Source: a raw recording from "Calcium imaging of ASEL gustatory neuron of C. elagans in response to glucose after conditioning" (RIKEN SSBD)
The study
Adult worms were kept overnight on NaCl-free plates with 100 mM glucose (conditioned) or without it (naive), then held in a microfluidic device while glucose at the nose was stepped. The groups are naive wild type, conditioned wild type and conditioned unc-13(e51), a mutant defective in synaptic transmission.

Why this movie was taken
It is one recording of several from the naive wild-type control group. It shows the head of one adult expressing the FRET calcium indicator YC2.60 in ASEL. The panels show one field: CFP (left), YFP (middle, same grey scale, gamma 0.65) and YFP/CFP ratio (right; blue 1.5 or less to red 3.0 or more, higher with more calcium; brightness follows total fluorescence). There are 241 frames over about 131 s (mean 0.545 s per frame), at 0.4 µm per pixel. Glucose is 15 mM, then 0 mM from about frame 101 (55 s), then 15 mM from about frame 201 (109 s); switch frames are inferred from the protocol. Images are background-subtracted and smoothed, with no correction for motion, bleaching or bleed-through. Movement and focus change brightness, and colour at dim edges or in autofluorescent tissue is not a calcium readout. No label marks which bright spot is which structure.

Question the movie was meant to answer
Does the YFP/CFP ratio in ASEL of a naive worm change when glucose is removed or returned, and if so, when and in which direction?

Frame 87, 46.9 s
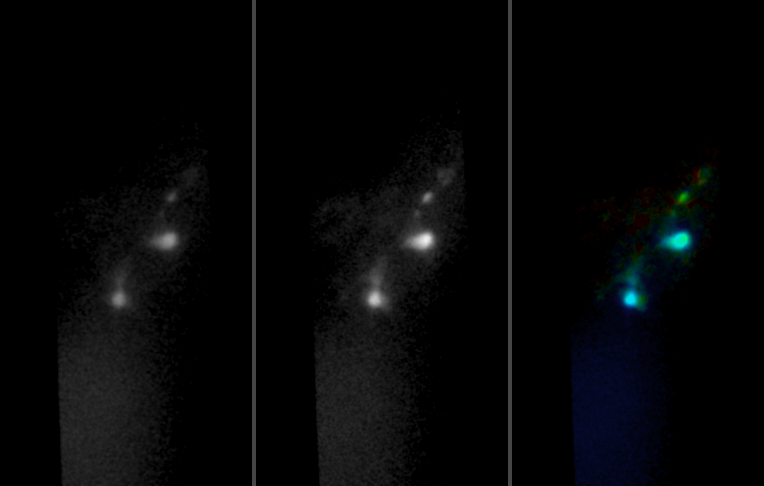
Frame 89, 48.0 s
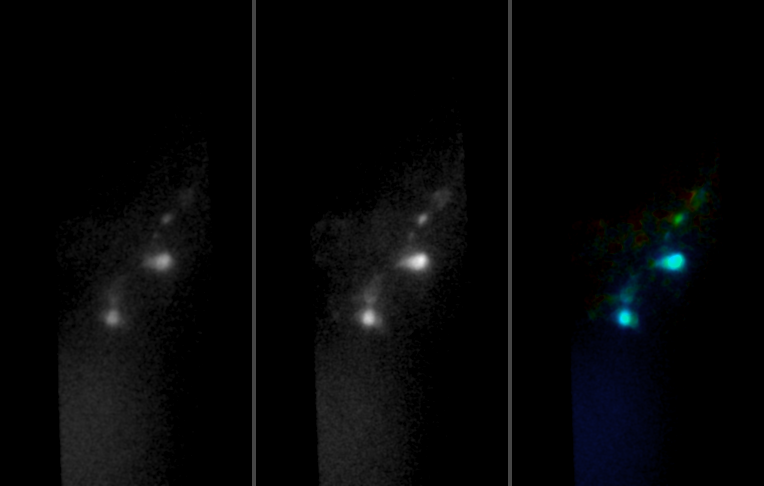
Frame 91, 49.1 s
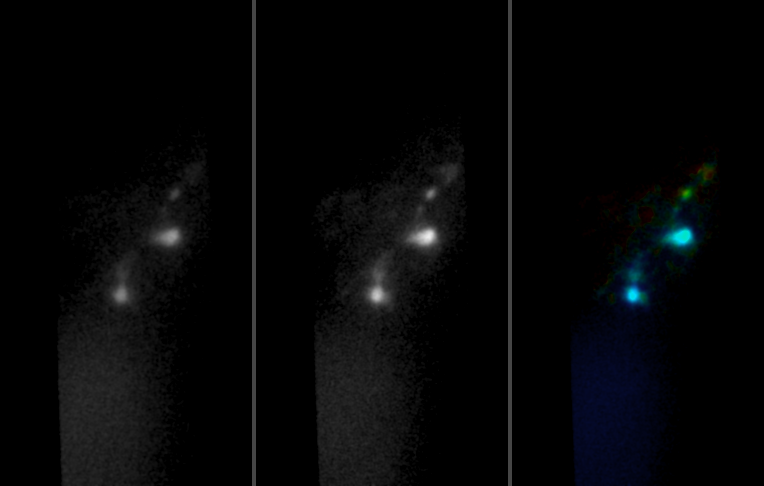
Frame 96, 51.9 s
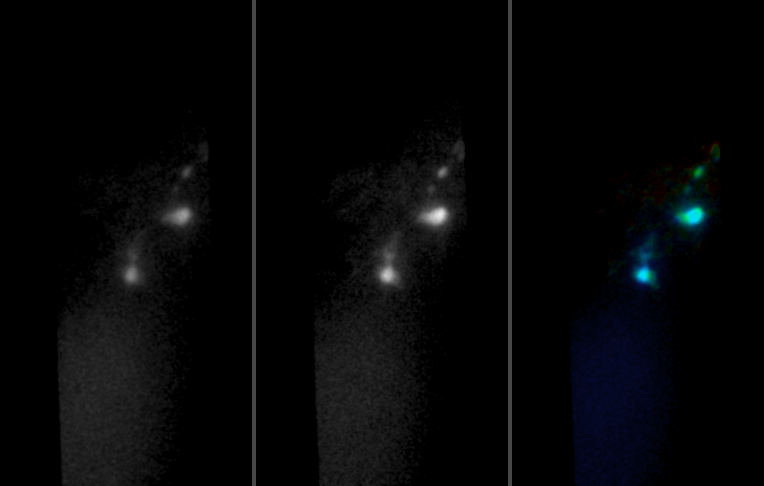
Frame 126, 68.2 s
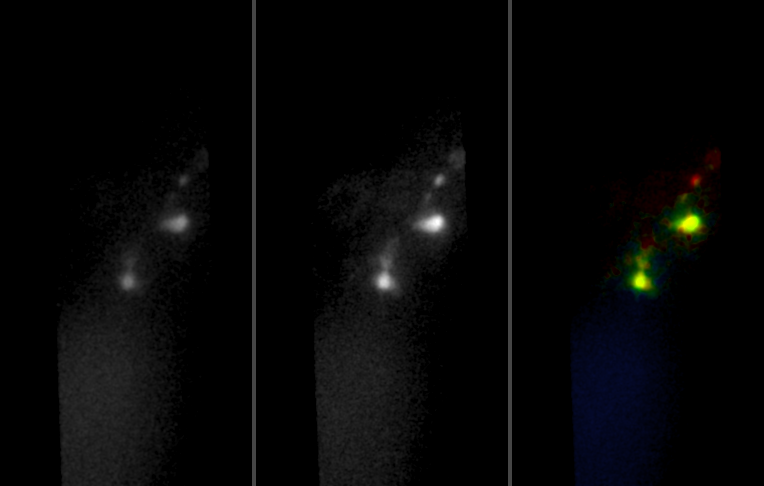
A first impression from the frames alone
Large, fast, sustained calcium rise at glucose removal in a naive ASEL. Both bodies go from a ratio of about 1.9 at 54.6 s to about 2.1 at 55.1 s and about 2.4 and 2.7 by 57.3 s, then stay near 2.5 to 2.6 until about 71 s (seen). CFP dims while YFP brightens, the later head slip is small, and the dim surrounding tissue keeps its low ratio. ASEL is known as an ON cell for NaCl increases, so a rise when a solute is taken away is unexpected. Glucose may tonically suppress the cell, directly or through inhibitory input. The cell may instead sense the osmotic, flow or ionic change of the switch (inference). It occurs without glucose conditioning, so it is not purely a learned response.

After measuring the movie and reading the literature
Removing glucose excites the worm's ASEL taste neuron
In all four worms examined that had not been fed high glucose, calcium in the ASEL taste neuron rose within about one to two seconds of glucose being washed from the nose and then stayed raised for tens of seconds, as the authors of this dataset already reported.

ASEL is known for responding when salt rises. In this naive worm it does the reverse for glucose: when the sugar leaves the nose, its calcium goes up. The first reader saw this correctly.

What is missing comes first. No mock switch, glycerol-matched switch, calcium-insensitive sensor or naive unc-13 worm is available, and switch times are inferred. The movies show a rise at removal; they do not show that glucose itself is sensed by ASEL.

Both bright bodies sit at 1.99 and 1.91 before the switch, pass 2.1 at frame 102, and average 2.43 and 2.68 over frames 107-116. CFP falls while YFP rises; the autofluorescent tissue does not follow. None of 92 pre-switch windows contains as big a step, and local background subtraction does not change it. The head slips at about frame 104, after the rise begins.

The rise repeats in 5 of 5 other movies by threshold. By the stricter test, all 4 of 4 naive worms and the one unc-13 worm pass, but the one conditioned wild-type worm fails: it has equally large rises without a switch. The main movie has the smallest step of the naive four, so 'large' applies only against its own noise.

The return is less tidy. The upper body barely changes in the first five frames after it, the lower body was already falling, and the unc-13 worm had fallen from 4.09 to 3.01 before it. Two naive worms began high and declined before removal. These speak against reading every change as glucose-driven, not against the rise at removal.

The best explanation, about 85%, is a glucose OFF response not needing unc-13-dependent release. The paper supports it with 12 unc-13 worms, though conditioned ones, a silent ASER, and buffers at 350 mOsm with glycerol. Glycerol may therefore change with glucose; that is inference. The return switch produces no rise in 6 of 6 movies, against a mere flow effect. Peptide or electrical relay and the receptor remain open.

None of this is new. The source paper, PMC10503759, found by search and opened, states that ASEL activity increases when glucose decreases. It reports that calcium stays high while glucose is low, that initial activation is equal with and without conditioning, and captions Fig 2C as plotting it for 14 naive worms. The contrast with sodium is in its Discussion and Fig 7. Figures could not be viewed.

The observation is confirmed; its interpretations are partly supported. It scores low because the paper already reports it.

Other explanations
Motion, focus, alignment or display artefact (<2%): against, reciprocal channels, flat tissue, rise before the slip, ring-corrected result unchanged, 4 of 4 naive worms.
Chance spontaneous rise (<1% for the four naive worms together; cannot be excluded for the single conditioned WT worm).
Osmotic or glycerol change (about 4%): osmolarity was adjusted to 350 mOsm with glycerol; glycerol may then change with glucose (inference), which no test separates.
Flow or valve switch (about 4%): ASER is reported not to respond, and the return switch gives no rise in 6 of 6 movies; no mock switch found in the passages read.
Relay by other cells: fast synaptic input (about 2%) against, unc-13 responds, but only conditioned unc-13 was imaged; peptide or electrical relay (about 5%) untested, and the authors leave peptides open.
Learned response: not the sole cause, 4 of 4 naive worms respond and the paper finds equal initial activation.

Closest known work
PMC10503759, opened: the same finding from, by inference, the same recordings. Left as new: nothing on the response itself; only our descriptive traces of the second body, strand and punctum in one worm.
PMC8429449, opened: ASEL calcium rises with NaCl increases; different stimulus, opposite sign.
PMC6401061, PMC6333676, PMC9232122, not opened, abstracts only: ASEL and NaCl; sign inversion in AWC. Related, not the same.

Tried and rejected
Motion as cause (rise precedes slip). Tissue background as cause (ring correction). Saturation and repeated frames (at most 10 saturated pixels in the main movie, up to 45 in another; no repeats). Bleaching or lamp change (tissue flat). Several automatic secondary peaks in a check merged with the brightest body or followed dim tissue and were not used; ratios up to 115 in naiveWT_12 are division by near-zero CFP.
Could processing produce it? The movie is not a projection or average. Frame-by-frame background subtraction, smoothing, 8-bit gamma display and excerpting can alter absolute ratios, but not plausibly opposite channel changes at the same frame in six movies. Uncorrected bleed-through also affects size, not timing.

